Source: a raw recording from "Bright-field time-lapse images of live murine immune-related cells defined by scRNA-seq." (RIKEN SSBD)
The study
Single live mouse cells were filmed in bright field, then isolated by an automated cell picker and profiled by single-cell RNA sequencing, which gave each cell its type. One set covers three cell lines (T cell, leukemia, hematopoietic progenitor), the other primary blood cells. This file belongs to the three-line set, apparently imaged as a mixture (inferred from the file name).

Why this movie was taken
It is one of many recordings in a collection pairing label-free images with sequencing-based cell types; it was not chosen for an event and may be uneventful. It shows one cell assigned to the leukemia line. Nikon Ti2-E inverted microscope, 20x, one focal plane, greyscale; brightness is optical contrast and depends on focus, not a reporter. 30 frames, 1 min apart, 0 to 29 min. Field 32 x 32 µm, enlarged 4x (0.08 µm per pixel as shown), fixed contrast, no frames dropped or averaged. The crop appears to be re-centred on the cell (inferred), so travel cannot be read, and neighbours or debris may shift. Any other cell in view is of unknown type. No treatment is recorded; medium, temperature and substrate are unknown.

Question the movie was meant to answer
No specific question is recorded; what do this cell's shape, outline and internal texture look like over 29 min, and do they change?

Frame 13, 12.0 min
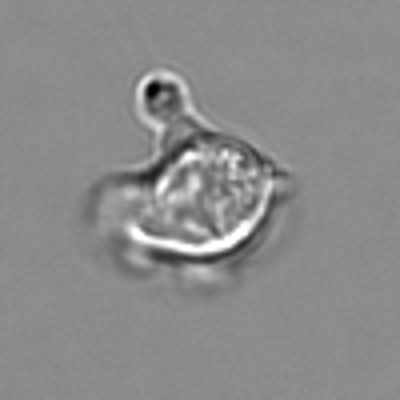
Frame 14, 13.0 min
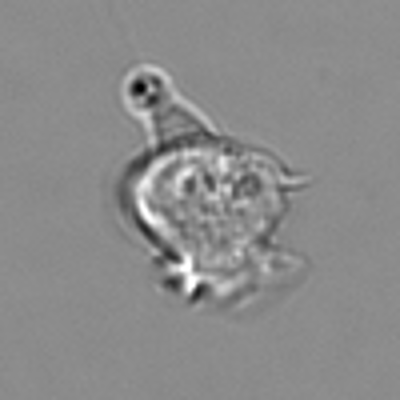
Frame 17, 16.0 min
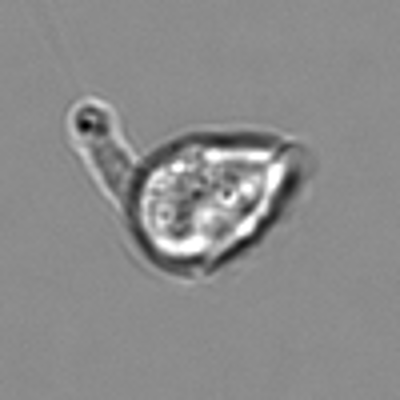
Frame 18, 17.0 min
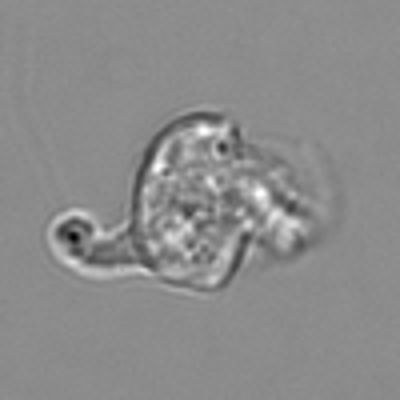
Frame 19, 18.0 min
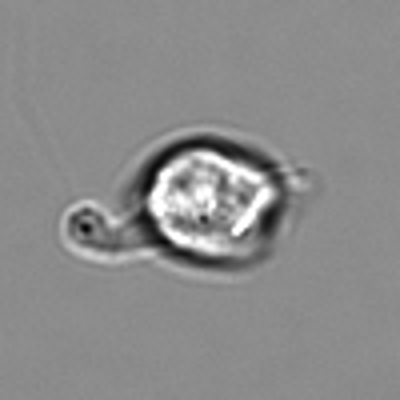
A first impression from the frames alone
A trailing fibre may act as a mooring line around which the cell swings. Seen: the fibre stays visible in many frames, is straight from the knob and bends sharply at 17 min; by the earlier measurements it keeps pointing back to nearly one spot while the tail-to-body axis turns far round. The knob's distance from that spot stays bounded until about 26 min and then grows. Known from other work: migrating cells leave retraction fibres, and T cells unable to release rear adhesions are held back by thin trailing extensions. Inference: one thin fibre could restrain the rear enough to convert crawling into an arc, which would be an unusual influence on leukocyte direction. The fibre may instead be slack and only record where the knob has been.

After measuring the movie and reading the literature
A trailing thread pivots about one fixed point
In one film of one crawling mouse leukemia cell, a thin straight thread runs from its tail toward one fixed spot on the dish and swings about that spot like a spoke as the cell turns; whether the thread steers the cell was not tested.

Whether the thread steers the cell could not be tested: there is no cut, no force and no adhesion image. What the movie can show is geometry, in one cell.

The crop follows the cell, so I first asked whether the thread points to a fixed place on the dish. Registering the faint background recovered the travel (139 of 160 pairs, residual 0.29 µm). Masking the thread as well changed no frame by more than 0.13 µm, and a debris dot returned to within about 0.1 µm eleven minutes later. Re-centring, 4x enlargement or the registration itself could therefore hardly have produced a common pivot; a single focal plane does leave height and slack out of plane unknown.

In dish coordinates, 14 of 14 fibre lines in frames 13-26 pass within 0.8 µm of one point predicted from the other frames; shuffled directions miss by about 4 µm. In three frames the fibre bends near there. The knob swept 106 degrees at 10.9 +/- 0.9 µm in frames 6-26, and the chord to the pivot carries more contrast than the knob's past path in 19 of 19 frames. The free part swings like a spoke. The fibre is faint: it beats the 95th percentile of random lines in 10 of 19 frames. Frames 13-19 alone place the pivot 4 µm away, since their lines are nearly parallel. Lines in frames 6-12 and 27-30 miss by 0.8-2.7 µm, two fits fail, and the last four frames converge elsewhere. The pivot is therefore claimed for frames 13-26 only.

Mooring is weaker. A circle fitted to the knob path centres 1.0 µm from the fibre pivot, and reordered paths are as constant in about 1% of cases, tested after seeing the path. But the knob had three resting places only, frames 12-26 fit another circle, and the body path fits none well. The knob-pivot distance fell from 12.7 to 10.0 µm, then reached 18.9 µm in four minutes while the body moved no slower. Between jumps the knob stood still and the body swung around it, so the knob's own adhesion is a simpler brake.

Of five other movies, none showed a pivot; one leukemia cell had trailing fibres but could not be tested, four had none that persisted. The record reports nothing on fibres. The nearest opened paper shows load-bearing tethers and pivoting in neutrophils rolling in flow; extensible tethers and restraining stuck tails are known. What is left is a pivoting fibre in one crawling leukemia cell: a new case of a known kind.

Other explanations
1. Mooring line that turns crawling into an arc (about 20%). For: radius 10.9 +/- 0.9 µm over 106 deg, as constant in only 0.6-1.4% of reordered paths (post hoc); circle fitted to the knob path of frames 6-26 centres 1.0 µm from the fibre-derived pivot; smoothed body heading ran from +115 to -116 deg in frames 1-22 and turned back later. Against: the knob had only three resting places, through which some circle nearly always passes; frames 12-26 alone fit a circle of R 6.2 µm centred elsewhere; the body path fits a circle poorly (rms 2.6 µm, other centre); the fibre lengthened freely; heading turned back from frame 23, before the fibre lengthened. Deciding test, cutting, cannot be run.
2. The knob's own adhesion is the brake. Part of the best explanation. For: it rests in frames 6-11, 13-19 and 21-24 (sd 0.2-0.8 µm) while the body turns 66, 82 and 47 deg about it. Against: does not by itself explain equal radii of the resting places (10.5, 10.7, 12.1 µm).
3. Slack trail lying on the knob's past path (under 5%). Lower contrast than the chord in 19 of 19 frames; above background in two. A fibre slack out of the focal plane is not excluded.
4. Artefact of re-centring, background or fibre-driven registration (under 5%). Tested by masking the fibre, by the dot and by shuffling.

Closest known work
Nearest, opened: PMC4928115 (passages). Neutrophils rolling under flow trail 2-30 µm load-bearing tethers; cells jump when one breaks and are said to pivot when an off-centre tether takes the load. Same: thin anchored tether and pivoting. Left as new here: a similar geometry in a crawling cell with no recorded flow, in one cell, without proof of load.
PMC8230032 (opened, passages): leukocyte tethers have a substrate anchor point, draw on a membrane reservoir and retract; force rises with elongation rate. Fits a straight extensible fibre; says nothing found on steering.
PMC2994845 (opened, passages): calpain-blocked T cells have a stuck trailing edge that restrains the front and slows migration. Differs: drug, broad adhesion, no pivot.
PMC7617726 (opened, passages): retraction fibres are substrate-anchored branched tubes tens of µm long; fewer migrasomes on turns. No steering in the passages read.
PMC12887596 (opened, passages): retraction fibres in amoeboid Dictyostelium. No steering in the passages read.
PMC8257581 (opened, no match for retraction fibre or tether): self-deposited spatial memory.
PMC3656870 (not opened): anchored tethers in monocyte arrest.

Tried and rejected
Built-in gain saturated and hid the fibre; replaced by local background subtraction. Neighbour registration failed at 17-18 and 19-20; solved with all pairs and repeated with the fibre masked. Automatic line fits failed in frames 8 and 9, look off in frame 1 and may lock on a dark flank. A joint pivot for frames 6-30 has rms 2.86 µm because of frames 8 and 9. Debris detector mostly caught cell edges in frames 13-20; the two dot positions were matched to the dot seen in a check. plate16_36 registration gave jumps up to 51 µm. Past-path model rejected. Radius nulls are post hoc.

